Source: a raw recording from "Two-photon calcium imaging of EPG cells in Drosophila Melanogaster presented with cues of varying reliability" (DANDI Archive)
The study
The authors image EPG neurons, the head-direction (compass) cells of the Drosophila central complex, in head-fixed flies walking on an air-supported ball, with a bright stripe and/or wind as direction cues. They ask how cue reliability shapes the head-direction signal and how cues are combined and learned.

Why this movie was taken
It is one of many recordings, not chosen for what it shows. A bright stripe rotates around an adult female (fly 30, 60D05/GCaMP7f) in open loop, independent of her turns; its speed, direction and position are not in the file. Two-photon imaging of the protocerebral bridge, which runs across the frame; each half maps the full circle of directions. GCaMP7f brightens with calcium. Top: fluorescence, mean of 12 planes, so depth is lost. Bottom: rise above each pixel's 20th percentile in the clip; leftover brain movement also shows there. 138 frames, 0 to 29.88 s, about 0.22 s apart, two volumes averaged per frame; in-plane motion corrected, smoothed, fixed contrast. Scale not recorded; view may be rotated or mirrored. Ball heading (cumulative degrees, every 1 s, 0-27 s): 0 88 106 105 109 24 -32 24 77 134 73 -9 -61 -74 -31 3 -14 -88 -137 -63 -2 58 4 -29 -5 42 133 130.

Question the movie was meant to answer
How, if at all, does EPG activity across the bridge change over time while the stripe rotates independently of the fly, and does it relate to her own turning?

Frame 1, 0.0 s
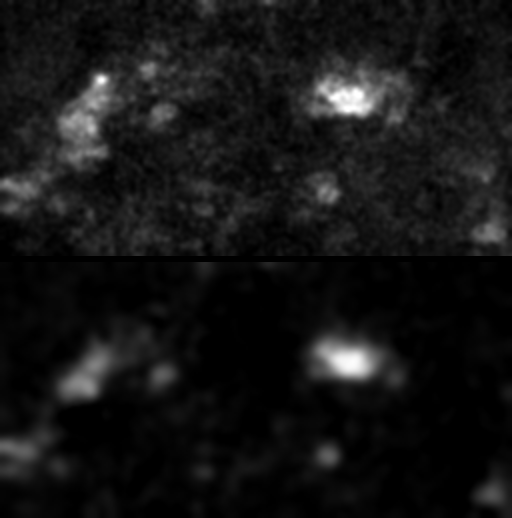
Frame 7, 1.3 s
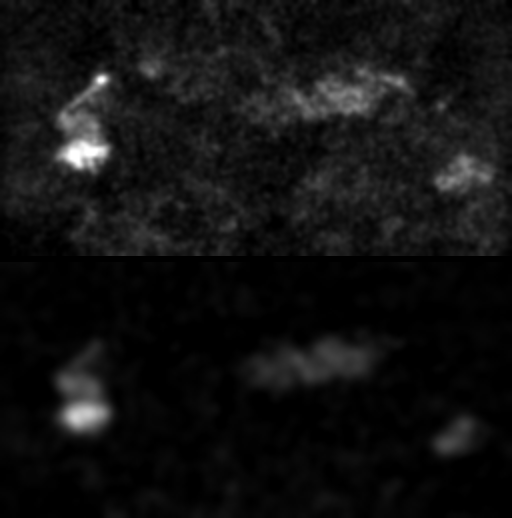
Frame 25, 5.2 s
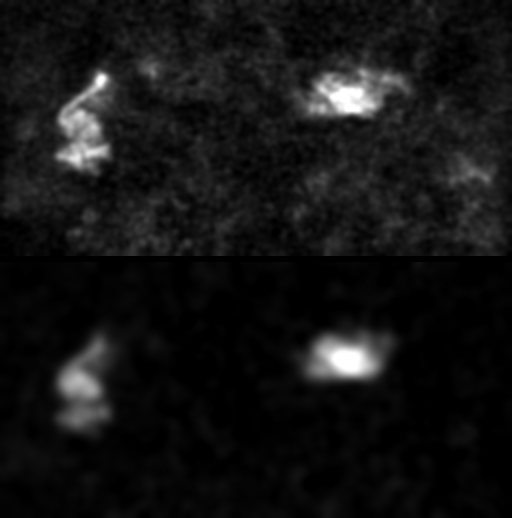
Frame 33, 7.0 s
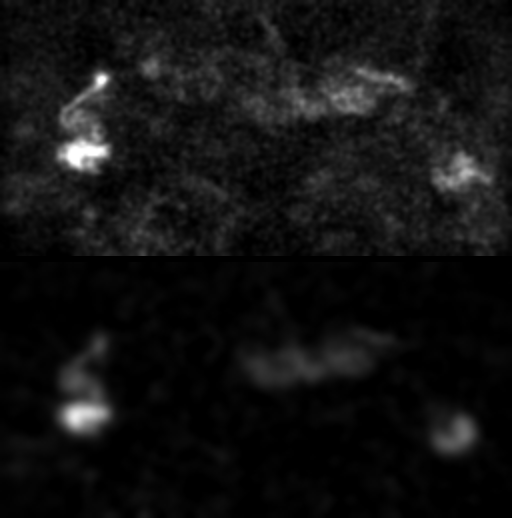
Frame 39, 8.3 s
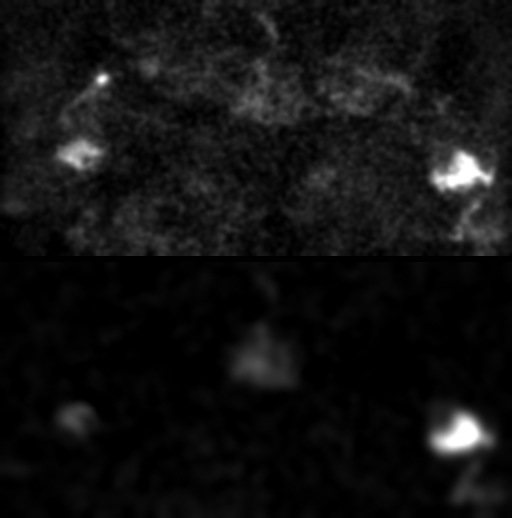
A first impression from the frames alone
Her turns reverse near the same two compass stages in each cycle, before and after the route changes. Seen, with 1 s ball sampling: heading peaks at about 4, 9, 15, 21 and 26 s, next to the medial group switching on near 3.8, 9.7, 15.4, 21.2 and 26.7 s. Heading troughs at 6, 13, 18 and 23 s come about 0.2-1.5 s before the second half's lateral end lights (about 7.2, 13.2, 18.7, 24.5 s). The notes mention a 6 s swing in heading, but not that both reversals stay locked to bump stages through the route switch. Inference: the fly may steer toward or with the stripe, with turn sign flipping when it passes ahead of and behind her. Bump position may then be a proxy for stripe side, or the compass itself may drive steering. This would make turning a consequence of the cue and not the cause of bump motion.

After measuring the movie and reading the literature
Fly's turns keep time with her compass cycle
While a bright stripe circled a walking fly, her turns reversed twice per cycle of her compass neurons, with her heading peaking near the same compass stage in five of five cycles, most simply because she steers by where the stripe is, although the stripe's position was not recorded.

What could not be tested comes first: the stripe's position is not recorded and heading is given once a second. That the stripe causes the turning is inference.

What is seen: the compass bump cycles about every 5.7 s, and so does turning. In 5 of 5 cycles heading peaks within 0.75 s of the right-medial group switching on (p 0.005). In 4 of 4, troughs precede the right lateral end, but by 0.25-1.51 s, and that lock is not significant (p 0.056). Peaks keep their stage before and after the route changes.

The lock repeats in 2 of 3 other open-loop trials, at 0.51 Hz in the same fly and 0.26 Hz in fly 63. The first does not pass surrogates that preserve its second-by-second alternation (p 0.056). Fly 66 shares a frequency but its turns do not clearly follow its bump (R2 0.16, p 0.12). Mismatched imaging and heading give R2 of 0.15 or less in 11 of 12 pairs. The frequencies lie near listed stripe speeds.

Is she steering by the stripe's position? In fly 30 the bump circles in opposite directions in two trials, yet she turns hardest at similar bridge positions, -80 and -59 deg. One fit predicts turn sign in 24 of 24 seconds, the reverse in 12 of 14, and 23 and 21 of 27 without window choice. But agreement holds only for delays of about 0-0.2 s and is gone at 0.4 s, and chance would bring two positions this close about one time in eight. It is one pair in one fly.

The route switch helps a little. Over the first 12.8 s a steady clock explains 57-69% of turn variance and undelayed bump position 14%. However, reading the bump 0.6 s after the turn raises that to 63%, and one of two bootstraps does not separate the models (share 0.071, the other 0.009). No single delay lets bump position explain both this part and the cross-trial match, which argues modestly against the compass driving the turns.

One part of the first interpretation is not supported. During the early swings the bump fits minus 0.8 times heading (R 0.86) better than steady drift (0.63), so her turns may have helped move it. Later a 62 deg/s drift fits far better (0.94 against 0.34).

Averaging planes or volumes blurs the bump but cannot create a rhythm in the ball record, and the clip is the whole file. Steering by the position of a revolving bar is established. The source text does not discuss turning here; Extended Data Fig. 7 could not be seen. This is a real, largely expected result: in these trials cue and self-motion are confounded.

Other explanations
1. The compass bump drives steering toward an internal goal (about 0.15). For: bump position explains turns well in late main, trial 2 and fly 63. Against: early main R2 0.14 with no delay. Early fit improves only when the bump is read after the turn, which a bump that causes the turn would not need apart from calcium delay; at that 0.6 s the fly 30 cross-trial agreement fails (2/24). Needed test: bump perturbation; not possible here.

2. Turns move the bump (about 0.10 as the main cause of the lock; plausible as an early contribution). For: in 0-12.7 s bump = -0.8 x heading fits R 0.86 against 0.63 for steady drift; early bump fit improves when the bump is read later than the turn; closed-loop fly 49 has the same sign (r -0.80, slope -0.72). Fly 30's own closed-loop movie gave only r -0.22. Against: from 12.8 s a 62 deg/s drift fits R 0.94, heading 0.34.

3. Motion-following (optomotor), varying with stripe position (about 0.07). Pure uniform following is contradicted by reversals twice a cycle; a position-weighted motion response predicts a shift of the preferred position between directions and is not excluded at 0.4 s delay, where the gap is 76 deg. Mean turning has the sign of bump drift (+4.6, -9.9, -19.8 deg/s).

4. Artefact or coincidence (about 0.03). Projection of 12 planes and two-volume averaging can blur bump position and delay it, but cannot create heading data, which come from the ball. Averaging ball turns over 1 s aliases the fast trials and cannot create the main trial's 5.7 s rhythm. The excerpt is the whole file (volumes 1-276 of 276). Motion correction and frame 1's misalignment do not matter: both bridge halves show the cycle.

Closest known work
Nearest: PMC10115446 (opened). Rigidly tethered flying flies steer against, then with, a bar revolving around them at 90 deg/s, depending on bar position. Same: turning set by bar position within each lap. Differs: flight, dark or motion-defined bars, no compass imaging. It cites Bahl 2013 on walking flies (not opened).

PMC3922833 (opened): steering varies with bar azimuth, citing Reichardt & Poggio 1976 and Bahl 2013 with a slowly revolving bar. No neural recording.

PMC10881393 (opened): open-loop bar jumps move EPG phase and flies make corrective turns; heading-minus-goal steering. Jumps, not continuous rotation.

PMC12279373 (opened): evoked bump jumps are followed by compensatory turns, so the compass-driven rival is real.

PMC5440168 (opened): P-EN velocity integration; passages read use closed loop or darkness.

PMC12321575 (source, opened): says orientation pathways may bypass the compass for wind.

Left as new: only that the turning rhythm is seen alongside the EPG cycle in the same walking flies during continuous rotation (2 of 3 flies clearly).

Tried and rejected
- PCA phase dropped for cross-movie work: not comparable between flies and collapses in fly 63.
- Fly 30's closed-loop movie could not show which bump position means stripe ahead: little turning, weak bump.
- Lead or lag of turning versus bump not testable at 1 s sampling; delay scans in a check bound it only loosely.
- Apparent mismatch of bump and ball frequency in the fast trials is explained by aliasing, a reading and not a separate measurement.
- My first report called the early decoupling and the 24/24 match stronger than they are; a check shows both depend on delay, so I lowered the probability.
- Ten literature searches did not return Bahl 2013 or a compass paper plotting turning during continuous stripe rotation.

